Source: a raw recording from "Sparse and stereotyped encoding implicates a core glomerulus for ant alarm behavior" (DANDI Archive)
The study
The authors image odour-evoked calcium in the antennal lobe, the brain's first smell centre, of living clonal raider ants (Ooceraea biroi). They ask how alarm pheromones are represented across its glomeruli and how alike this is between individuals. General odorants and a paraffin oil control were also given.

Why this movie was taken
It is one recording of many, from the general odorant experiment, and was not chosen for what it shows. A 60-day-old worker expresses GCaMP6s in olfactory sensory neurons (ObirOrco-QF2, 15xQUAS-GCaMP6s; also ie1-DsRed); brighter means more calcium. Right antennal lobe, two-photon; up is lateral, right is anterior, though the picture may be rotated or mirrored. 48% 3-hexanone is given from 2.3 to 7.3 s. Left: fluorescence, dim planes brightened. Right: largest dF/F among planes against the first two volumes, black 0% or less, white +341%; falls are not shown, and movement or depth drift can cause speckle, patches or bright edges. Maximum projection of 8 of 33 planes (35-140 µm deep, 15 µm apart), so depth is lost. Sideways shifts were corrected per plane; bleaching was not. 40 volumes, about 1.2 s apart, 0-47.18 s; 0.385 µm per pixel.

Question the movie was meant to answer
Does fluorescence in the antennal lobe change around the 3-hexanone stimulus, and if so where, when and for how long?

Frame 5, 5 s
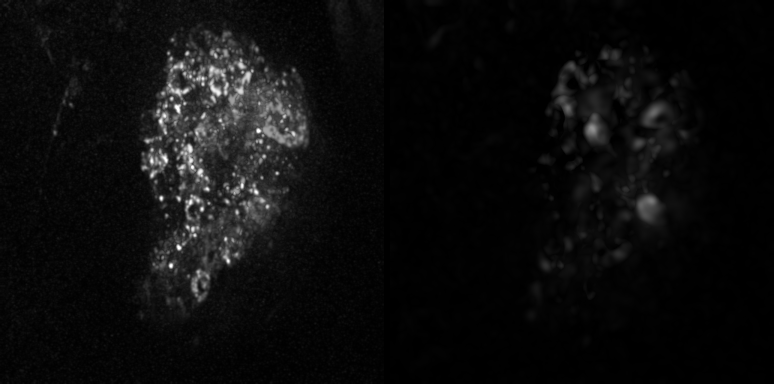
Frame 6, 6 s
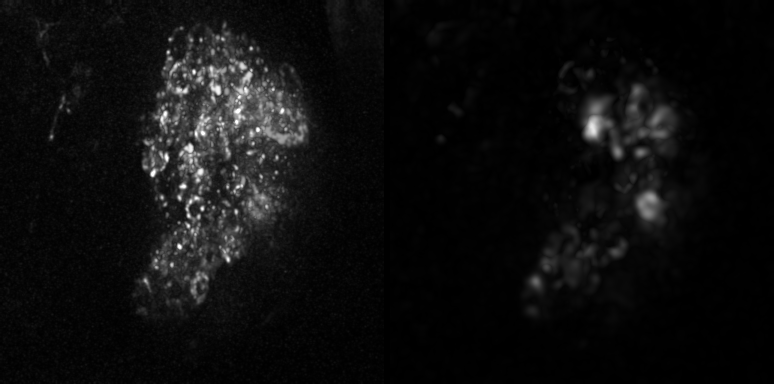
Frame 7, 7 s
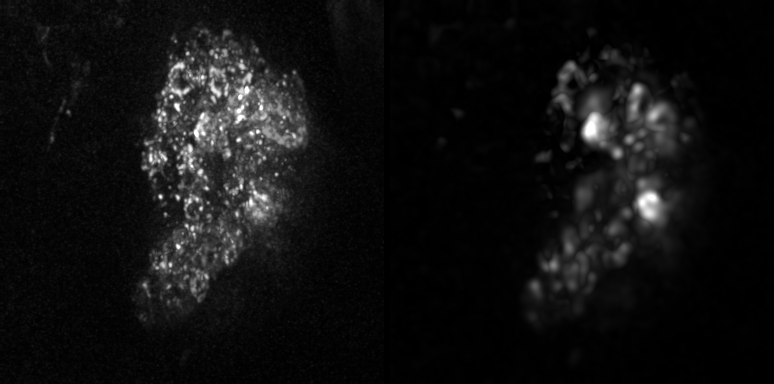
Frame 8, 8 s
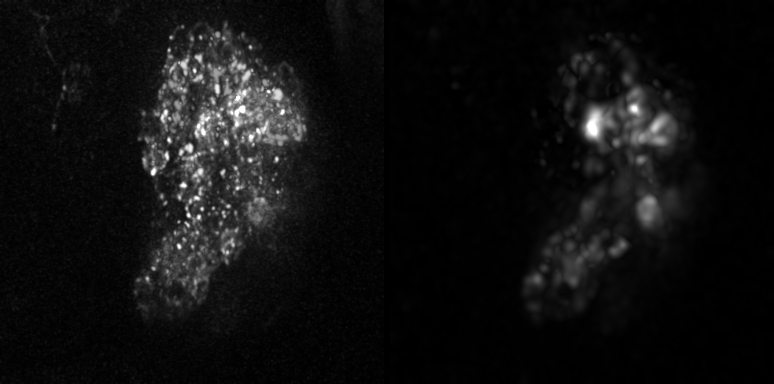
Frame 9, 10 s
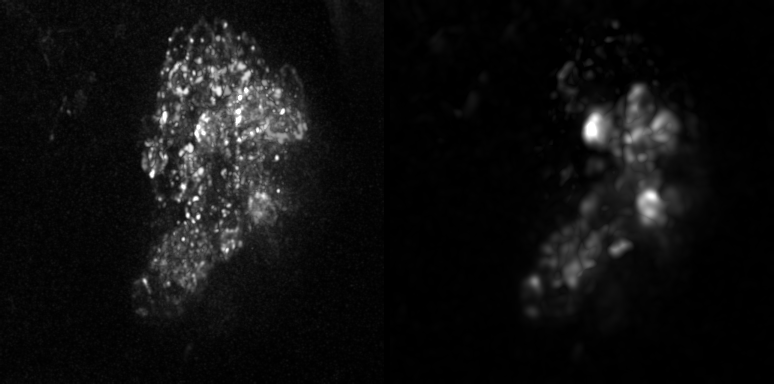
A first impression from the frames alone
Near-maximal presynaptic calcium persists for almost 38 s after a 5 s odour pulse. Seen: the area rises by 5 s and still reaches the top of the dF/F scale at 16, 19, 25, 30, 34 and 45 s, with its rim bright in raw fluorescence. The notes judge the 30 and 45 s views well matched and the signal equal. Known: GCaMP6s decays over seconds, so indicator decay alone probably cannot explain this. Inference: lingering 3-hexanone, slow odour unbinding, lasting receptor current or self-sustained firing in one receptor population. A long presynaptic after-response in only some glomeruli could carry a memory of recent odour. Late peaks may be inflated if the baseline volumes missed this glomerulus's brightest depth.

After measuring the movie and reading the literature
One ant smell glomerulus stays bright after odour
In one clonal raider ant, in 2 of 2 movies of a 5-second puff of concentrated 3-hexanone, one spot in the first smell centre was still about twice as bright as before or more in most usable late frames, but its 'full-scale' flashes come partly from brain movement and it may not be uniquely slow.

What is missing comes first: no odour-clearance trace, paraffin oil movie, dose series or full 33-plane registration was available, so the cause of the signal is untested.

Glomeruli gather the axons of smell neurons that share a receptor. In this worker a 5 s puff of 48% 3-hexanone lit several, and one near the narrow end of the lobe was still bright half a minute later. Is that lasting calcium or a moving brain?

Both contribute. Mean dF/F is about 10% before odour, 238% at 7 s, 253% at 30 s and 256% at 45 s, but drops to about 90-100% between peaks and ends at 63%. The swings follow a motion component computed from tissue outside the glomerulus. The 'full-scale' moments are favourable depth phases, clipped by the display, in a projection of 8 of 33 planes.

Motion does not explain the tail itself. In 13 of 14 late frames with a matching pre-odour frame, the glomerulus exceeds 1.5 times baseline; across 159 discs in the lobe the median is 0.98 and the five highest all lie on or beside it. The same ant's second 3-hexanone movie gives 8 of 8, though there another glomerulus is equally raised. Its isopropanol movie is flat at this position, despite heavy motion and approximate alignment.

Two stronger claims fail. First, the glomerulus is not shown to be uniquely slow. Model fits favour it (86 s with an open bound, and 49 s, against 15-32 s for two neighbours), but it ranks second of 10 and first of 12 responders with overlapping intervals, and motion-matched slopes include zero in both movies. Second, other ants do not establish it. In one, dF/F suggests a slow glomerulus but raw brightness is nearly back to baseline, in an area that looks clipped. In the other, the signal halves and rises again as the tissue pattern changes.

I infer residual odour from a very concentrated source plus slow calcium clearance, with a sensitive receptor population held on longest. Slow termination at a particular receptor is possible: some fly neurons fire for minutes after a half-second puff. Prolonged calcium in fly receptor axons is published, and there it did not predict past odour identity, so 'memory' is unsupported. Ant projection neurons also return slowly. What is new is at most one ant example, without controls for lingering odour.

The source paper could not be read. The group's follow-up describes 48% general-odorant responses in six glomeruli and integrates frames 6-40, so such tails may already be plotted.

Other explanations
(1) Depth motion or projection creates the whole tail: about 5%. For: G's amplitude follows motion phase; only 8 of 33 planes are projected, with the brightest plane chosen per pixel, and matched frames correlate only 0.75-0.87. Against: 13 of 14 and 8 of 8 matched late frames, and in the main movie the disc null singles out G.
(2) Receptor-specific prolonged activation rather than residual odour: about 15-20%. For: A fades faster in the same air, and there is a fly precedent. Against: differing affinity for one declining residue gives the same picture; other glomeruli are also slow.
(3) Display scaling and baseline choice: explain 'near-maximal' but not the raised linearised brightness.
(4) Self-sustained firing or memory: under 5%, untested.

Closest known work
Nearest: PMC4735300 (opened): a fly receptor neuron keeps firing for minutes after a 0.5 s puff of certain odorants, and other receptors given the same odorant do not. Differs: fly, spikes, other odorants, evidence against lingering odour. What is left as new here is only a possible ant example, one glomerulus in one ant, without those controls.
PMC5960692 (opened): prolonged calcium in fly receptor axons after odour offset, with measured near-rectangular pulses; axon patterns did not predict past odour identity, which weakens the 'memory' reading.
PMC2841603 (opened): Camponotus ant projection neurons return over several seconds, sometimes with a prolonged tonic component. Differs: second-order neurons, 1 s odour, shorter tail.
PMC11265976 (opened): same ant line and odorant, very broad activation at 48%, especially in young ants.
PMC13733831 (opened, abstract only): spontaneous activity in pupal ant receptor neurons.

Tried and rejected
- Motion alone: rejected for this ant by matched frames and, in the main movie, the disc null. In rec_15998535 the null is weaker: G's disc ties with discs on A and others (2.16, 2.16, 2.13), as A is also still raised.
- Clean near-maximal plateau: rejected.
- G uniquely slow: not established; second of 10 and first of 12 with overlapping intervals, and slopes include zero.
- Equal at 30 and 45 s as proof of no decay: not accepted, match r=0.75.
- rec_15991341 as a repeat (claimed in my first version): withdrawn, since raw and dF/F disagree.
- Late rise in rec_15999096 as reactivation: not accepted.
- Same glomerulus across ants: not established.

